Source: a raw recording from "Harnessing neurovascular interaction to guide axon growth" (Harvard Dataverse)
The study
The authors grow microvessels from human brain endothelial cells (hCMEC/D3, unlabelled) and GFP-labelled human brain vascular pericytes in a collagen/hyaluronan hydrogel inside a microfluidic device. No neurons or axons are described in this assay.

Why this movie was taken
It is one of many stage positions recorded for a barrier assay. 4-kDa FITC-dextran is perfused through the gel, outside the vessels (cells and dye inferred from the paper); the pump rate is 3 µL/min by file name. Some recordings in the set add 10 U/mL thrombin; none is stated for this one. Device 5, about day 6; flow or static culture unknown. GFP and dextran share one grey channel: bright cells are GFP, diffuse signal is dextran, and dye-excluding cells or lumens look dark. A lumen need not be present. Single confocal plane, 1.24 µm/pixel (field about 635 µm), 76 frames about 40 s apart, 0 to 54.0 min, with pauses after frames 46, 52, 60 and 68. The field starts about 79 min into the session; perfusion onset is unrecorded. Contrast is fixed, gamma 0.7. Frames are not registered, so gel or focus drift can shift cells or take them out of plane; scattered seams or other-plane frames are scan artefacts.

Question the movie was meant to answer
How is dextran distributed between the gel and any vessel lumens over time?

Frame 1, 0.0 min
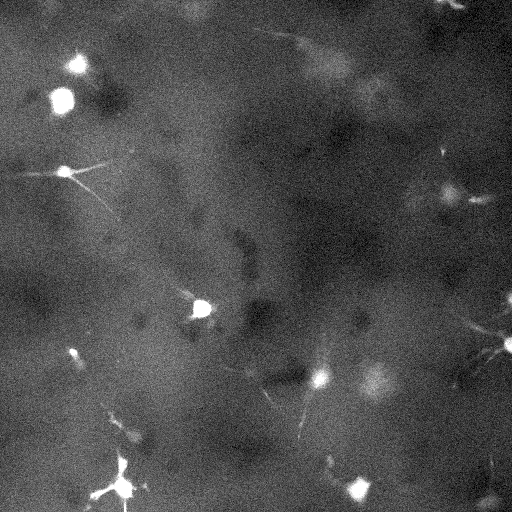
Human brain pericytes and unlabelled hCMEC/D3 endothelial cells share a collagen/hyaluronan gel here, where the endothelium is meant to assemble into tubes that pericytes then wrap and stabilise. In brain capillaries, tight junctions between endothelial cells restrict passage between blood and tissue. The assay probes that seal from outside: 4-kDa dextran, only a few nanometres across, should move easily through the gel's pores, so a closed, sealed lumen should stay darker than its surroundings, while a leaky one should fill.

At this moment the GFP pericytes are scattered individually. Several extend long, thin processes, as in the three-armed cell in the close-up, showing adhesion and spreading in the matrix; others are compact and rounded, perhaps poorly spread, dividing or dying, which one frame cannot settle. None clearly outlines a vessel. The diffuse gel signal is modest and uneven, so some dextran has probably arrived, although background and out-of-focus GFP may contribute. Small dark areas, including a short curved strip near the centre and an elongated one beside a process-bearing pericyte, exclude signal. They could be unlabelled endothelial cell bodies, short cords or lumens; no continuous, walled tube is evident. How they behave as dextran in the gel changes will be more informative than their present darkness.

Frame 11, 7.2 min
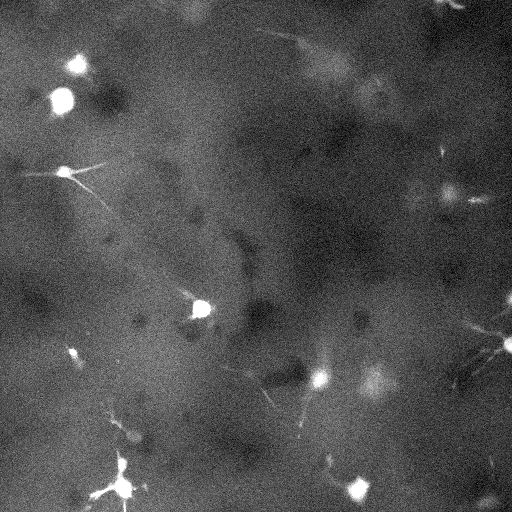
The gel is slowly gaining dextran. Its diffuse signal rises by about 5% over these seven minutes, a little at a time and across the whole field, with no advancing front. Delivery through the gel therefore still outpaces whatever carries dye away; bleaching would have lowered the signal instead.

The small dark areas persist beside the process-bearing pericyte and beneath the central rounded one. Dextran of about 3 kDa diffuses at roughly 130 µm²/s in water [PMC3821608], so even somewhat slowed it should cross tens of micrometres of open gel within seconds to a minute, and slow diffusion alone would not keep these areas dark. A membrane barrier probably does, but intact endothelial cell bodies would exclude dye as well as a sealed lumen. The curved central strip keeps its outline, about 20 µm wide and 60 µm long.

The pericytes stay anchored. Their bodies hardly move and main processes persist; small changes at faint tips are too close to plane changes to call retraction.

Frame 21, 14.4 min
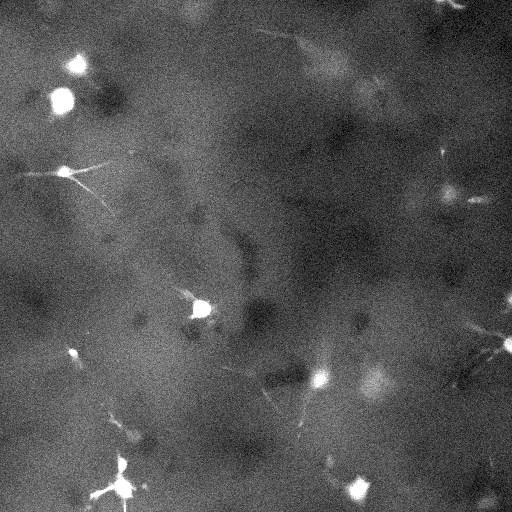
The gel keeps accumulating dextran at about the same slow pace: its diffuse signal gains another 6%, making about 12% since the start, still without a front. The small dark areas do not fill. The difference between them and the surrounding gel holds or grows slightly, so their membranes are still excluding dye at 14 min.

Size offers a weak clue to what they are. The smallest round ones, roughly 15–20 µm across, fit single unlabelled endothelial cells. The bar beside the process-bearing pericyte, about 55 µm long, could be an elongated cell, a short cord or a lumen segment; without a resolved wall its outline does not show tube formation. The broad dim region right of centre has soft edges and is probably uneven dye or optical depth, not a vessel.

The curved strip keeps its shape. Pericytes stay anchored; any change at the three-armed cell's upper tip is too small to call growth.

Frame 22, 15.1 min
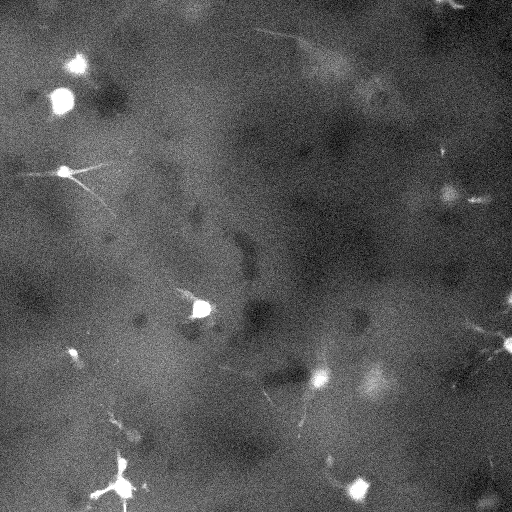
The cells and dye compartments did not visibly change over these 40 seconds, apart from a further gain of about 2% in the gel's dextran signal. The curved central strip, the small round bodies and the bar keep their positions and edges to within the noise of a single frame, so neither remodelling nor a depth shift needs to be invoked.

The rounded bodies have fairly clean edges, which favours discrete dye-excluding cells over mere unevenness in the gel. The strip is bounded on both sides, as expected of an elongated cell or short cord, but no wall separates from an interior. Next to the faint, out-of-focus pericyte, a round dark patch roughly 20 µm across sits within the GFP haze, and the preceding frames taken together show it too. That is the size of a whole cell, so an adjoining unlabelled cell that excludes dye is likelier than a vacuole.

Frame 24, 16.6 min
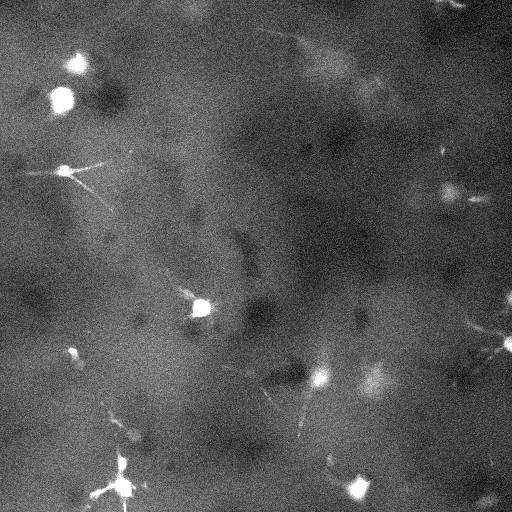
The pericytes and dye-excluding bodies probably held still over these 90 seconds, shifting together by only about 1 µm, while the gel's dextran signal rises by a further 1% or so. The bar and the curved strip keep their shapes. The dark patch beside the faint, out-of-focus pericyte is hard to see in this noisier view but stays in place, as expected of a dye-excluding cell next to that pericyte.

At 15.8 min the scan briefly sampled another depth in the lower half of the field, showing how the cells extend in three dimensions. The soft glow right of the process-bearing pericyte resolves into a compact GFP cell body with short, pointed processes, while that pericyte's upward haze becomes a distinct process. Some diffuse signal in the main plane is therefore out-of-focus GFP, not dextran. Dark areas also appear near the bar, central round body and small body to its right at that depth, suggesting volumes with some thickness. Without a resolved wall or continuous tube, cells, short cords and lumens all remain possible.

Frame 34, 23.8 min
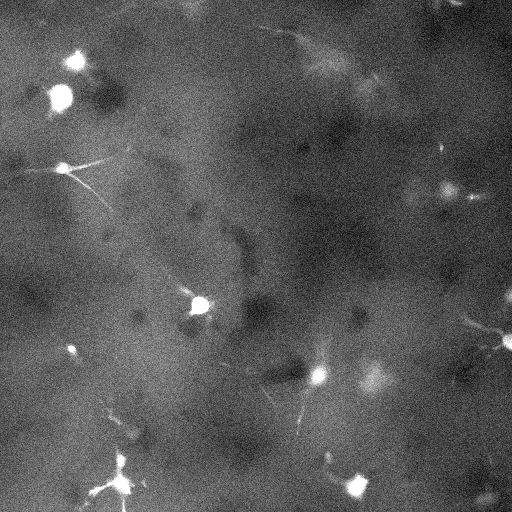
The gel goes on gaining dextran slowly, about 4% more in these seven minutes and about 20% since the start, with no front, while the dark bodies do not fill. Every pericyte and dark body moves together by about 4 µm in one step between 21.6 and 22.3 min, equally in all parts of the field, so the gel or stage shifted rather than the cells migrating. The three-armed pericyte keeps all its processes. The faint lower branches of the pericyte at the right edge dim, probably from a small accompanying depth change rather than retraction.

The longer the dark bodies stay unfilled, the more they constrain. In other work, hCMEC/D3 monolayers pass 4-kDa dextran at about 0.7 × 10⁻³ cm/min [PMC3623852]; at that permeability, a closed lumen 15–20 µm wide should equilibrate within a few minutes and so follow a gel that brightens this slowly. Persistent darkness therefore modestly favours solid cell bodies or cords over small lumens. An unusually tight endothelium, or a lumen flushed by flow, would also fit; no wall is resolved to decide.

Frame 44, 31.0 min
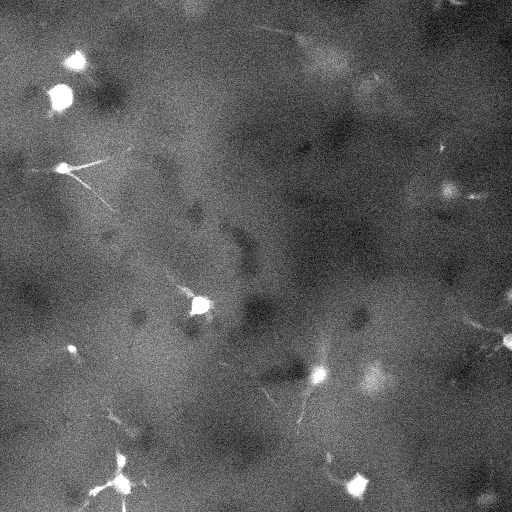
The gel keeps gaining dextran at the same slow rate, another 5% or so and about a quarter since the start, and no dark body fills by 31 min. This also bears on cell health: a cell with a ruptured membrane would normally admit a 4-kDa molecule, so any of these bodies that are single cells probably still have intact membranes. The curved strip, the round bodies and the bar keep their size and outline.

The right-edge pericyte's faint lower branches partly return, supporting the view that their earlier dimming was not retraction.

The three-armed pericyte's lower process may reach a few micrometres farther, but its opposite arm dims, so tilt or focus explains this as well as growth. The central rounded pericyte has neither divided, spread nor fragmented; half an hour cannot exclude a slow mitosis, but a stable, poorly spread cell fits better.

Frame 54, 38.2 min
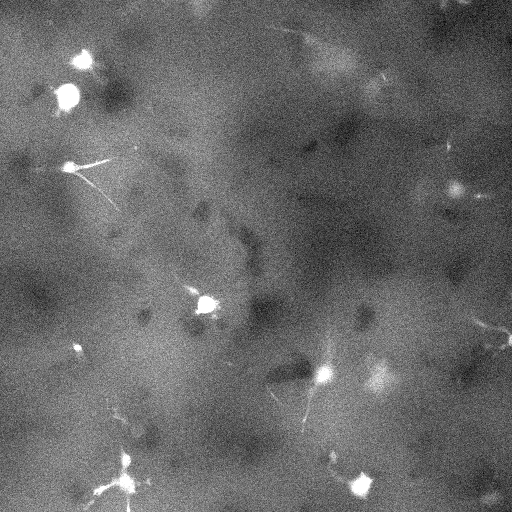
Dextran delivery to the gel speeds up. The diffuse signal rises by about 20% over these seven minutes, roughly half of it in the last minute and a half, and no dark body fills by 38 min. The gel moves at the same time: between 36.7 and 38.2 min the cells shift sideways, by about 7 µm around the upper pair of pericytes but only about 4 µm around the branched pericyte at the opposite edge. Neighbours keep together, so the cells are not migrating; the uneven shift means the gel itself strained slightly. A change of flow or pressure in the channel could explain both the faster delivery and the strain, but neither is recorded.

The bar beside the process-bearing pericyte keeps its size while standing out more against the brighter gel. It is a tapered profile about 55 µm long and 25 µm across at its wider end, which nearly abuts the GFP cell body. That is large for one rounded endothelial cell and fits a spread cell, a short cord or a closed lumen segment better. No wall is resolved, so lumen and cell mass still cannot be separated. The closeness could be early pericyte–endothelial association, but the pericyte's visible processes run past the bar rather than wrapping it.

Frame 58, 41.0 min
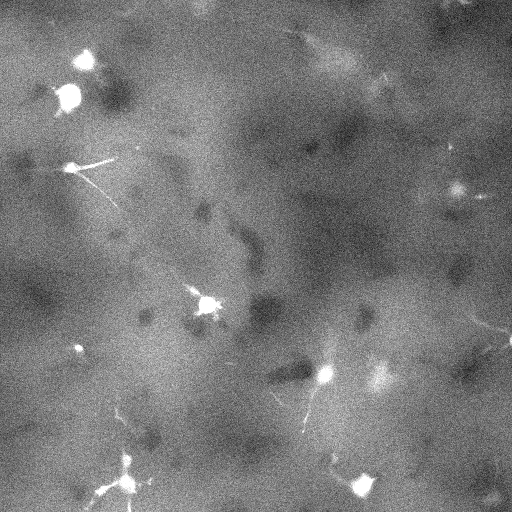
A surge of dextran is sweeping into the gel: the diffuse signal climbs by about 22% in under three minutes, almost as much as in the whole first half hour. The half-way point of the rise comes first around the branched pericyte, near 39 min, and about a minute and a half later at the opposite corner, an apparent front of 5–8 µm/s. At 130 µm²/s, diffusion alone would need some 20 minutes to cross the field, so flow through the gel, or supply from above or below, probably carries the dye.

The surge tests the dark bodies. Their interiors brighten with the gel without a clear delay, as glow from dextran above and below them would, while the gap between body and gel widens. None fills by 41 min. The cells jitter together by a few micrometres, back and forth, so none is migrating. The central rounded pericyte shows more short spikes, perhaps through a small depth change.

The bar shows a darker end about 25 µm across next to the pericyte and a paler stretch beyond it, a difference faintly present earlier too. That modestly favours two adjoining endothelial cells or a short cord, although a tapered or irregular lumen remains possible. The body below the strip is about 37 by 48 µm, large for a single rounded cell, so it may be a cluster or a lumen cut across; neither it nor the strip shows a wall.

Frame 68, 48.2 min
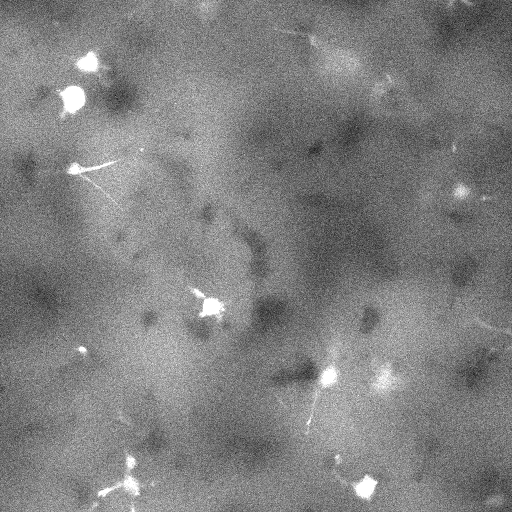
The dextran surge is levelling off. The gel gains about 9% more, most of it by 44 min, and then stays nearly constant, as if supply and loss now balance. The dark bodies remain well below the gel as it plateaus, and no dark body fills by 48 min.

The broad, soft-edged dim region right of centre brightens with the rest, so dye or glow from dye reaches it, but it stays darker. Free 4-kDa dextran should level a difference of that width within minutes, so dark cells out of plane, gel structure or optical depth are likelier causes than slow dye arrival alone.

The pericytes stay anchored while the gel moves. At 46.1 min it springs back by about 6 µm around the upper pericytes and about 3 µm at the opposite edge, then returns, as a slightly strained elastic gel would. In the three-armed close-up pericyte, whose third arm has faded, the lower process weakens while the upper remains and a small GFP spot beyond its tip brightens. That spot lies nearly in line with the process at a fixed distance from the body, so it is probably a distal part of the same arm dipping through the section, giving a reach of about 80 µm without growth. The branched pericyte dims too; tilt or focus explains this better than retraction.

The bar's two-part profile persists, still without a resolved wall.

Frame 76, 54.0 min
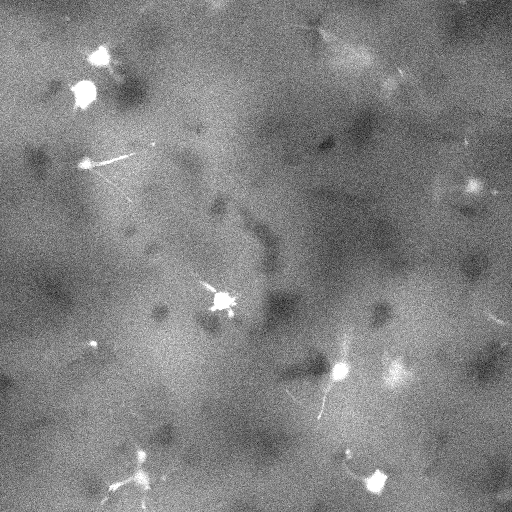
The gel has reached a plateau, gaining under 1% in these last minutes, with about twice the diffuse signal it had at the start. No dark body fills by 54 min. After the surge, at the permeability reported for hCMEC/D3 monolayers [PMC3623852], a closed lumen as wide as the bar or the body below the strip should have filled within a few minutes, yet the gap to the gel has held for about ten. Intact cells or cords therefore fit better than ordinary closed lumens; an exceptionally tight or flushed lumen is not excluded, and without a resolved wall or continuous tube, the movie cannot measure vessel barrier function.

All cells shift together by about 15 µm, in separate steps of roughly 5, 6, 3 and 2 µm and almost equally across the field, so the gel or stage is slipping rather than the cells migrating. At 53.3 min the scan's lower part again samples another depth: the soft glow resolves into a compact GFP body, as at 15.8 min, while extra dark bodies appear and the neighbouring pericyte's lower process seems cut short. That process is back 40 seconds later, so it did not retract.

The close-up pericyte's upper arm points at the distal spot, supporting one long arm. The central pericyte's lower knob was already faintly visible by 24 min and has brightened gradually, while the soft glow sharpens and the branched pericyte fades. A slow drift in depth explains all three, so the knob need not be a new protrusion.

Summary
The assay tests a barrier from outside: small dextran moves through the hydrogel, while intact cell membranes or sealed endothelium keep it out. GFP pericytes were scattered, some rounded and others extending long processes, among discrete unlabelled bodies. No continuous, walled vessel appeared at any time.

The gel accumulated dextran from the first frames, in three phases. Its diffuse signal rose slowly, by about a quarter over 31 min; it then surged by about half again between roughly 37 and 44 min, and levelled off at about twice the starting value. Neighbouring fields of the same device show a similar rise in turn, over several minutes, not all at once, so dye arrival is likelier than a lamp or detector change. The dark bodies kept their size and stood out more as the gel brightened.

The cells were displaced together in steps from about 22 min onward. Around the surge the shift was unequal across the field and partly sprang back, so the gel itself strained slightly; a flow or pressure change could explain both, but none is recorded. Pericytes did not visibly migrate or divide. A slow drift in depth explains most changes in their processes.

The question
Partly. In the gel, dextran is patchy and rises throughout until it plateaus near 44 min. The surge reached one corner about a minute and a half before the opposite one, an apparent 5–8 µm/s. Diffusion at about 130 µm²/s [PMC3821608, 3-kDa dextran in water] would need some 20 minutes to cross the field, so flow or supply from out of the plane probably carried it. Out-of-focus GFP adds to the haze.

The central strip, the larger body below it and the bar beside a pericyte stayed darker than the gel throughout. Their interiors brightened with the gel without a clear lag, as expected of glow from dextran above and below, and the gap to the gel widened and then held for about ten minutes. At the permeability reported for hCMEC/D3 monolayers [PMC3623852], closed lumens of these widths should have filled within a few minutes. Intact cells or cords are therefore likelier, though a very tight or flushed lumen remains possible. Because no lumen is resolved, the lumen half of the question and vessel permeability remain unanswered.

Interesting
First, several pericytes lie close to dark bodies: the bar, the body beneath the central pericyte, and one near the upper-left pair. The bar has a darker end and a paler stretch throughout, as two adjoining cells might. This could be early pericyte–endothelial pairing, but confidence is low because chance may explain it. Endothelial labelling (CD31), z-stacks and comparison with randomised positions would test it.

Second, the central pericyte gains short spikes and a brighter knob, and the rounded upper-left pericyte gains points. They may be starting to spread, but confidence is low: the knob was faintly visible by 24 min, and other cells come into or leave focus at the same time. Registered z-stacks with an actin reporter would decide.

Third, the broad dim region right of centre brightens with the gel but stays darker, even after the surge levels off. Free dextran should level such a difference, so out-of-plane cells, denser gel or optical depth are likelier. Fixed proportional shading alone fits poorly, because this region brightened proportionally more than the gel beside it. Confidence is moderate that it is not only a transient gradient. Photobleaching recovery, collagen reflectance and z-stacks would distinguish these.

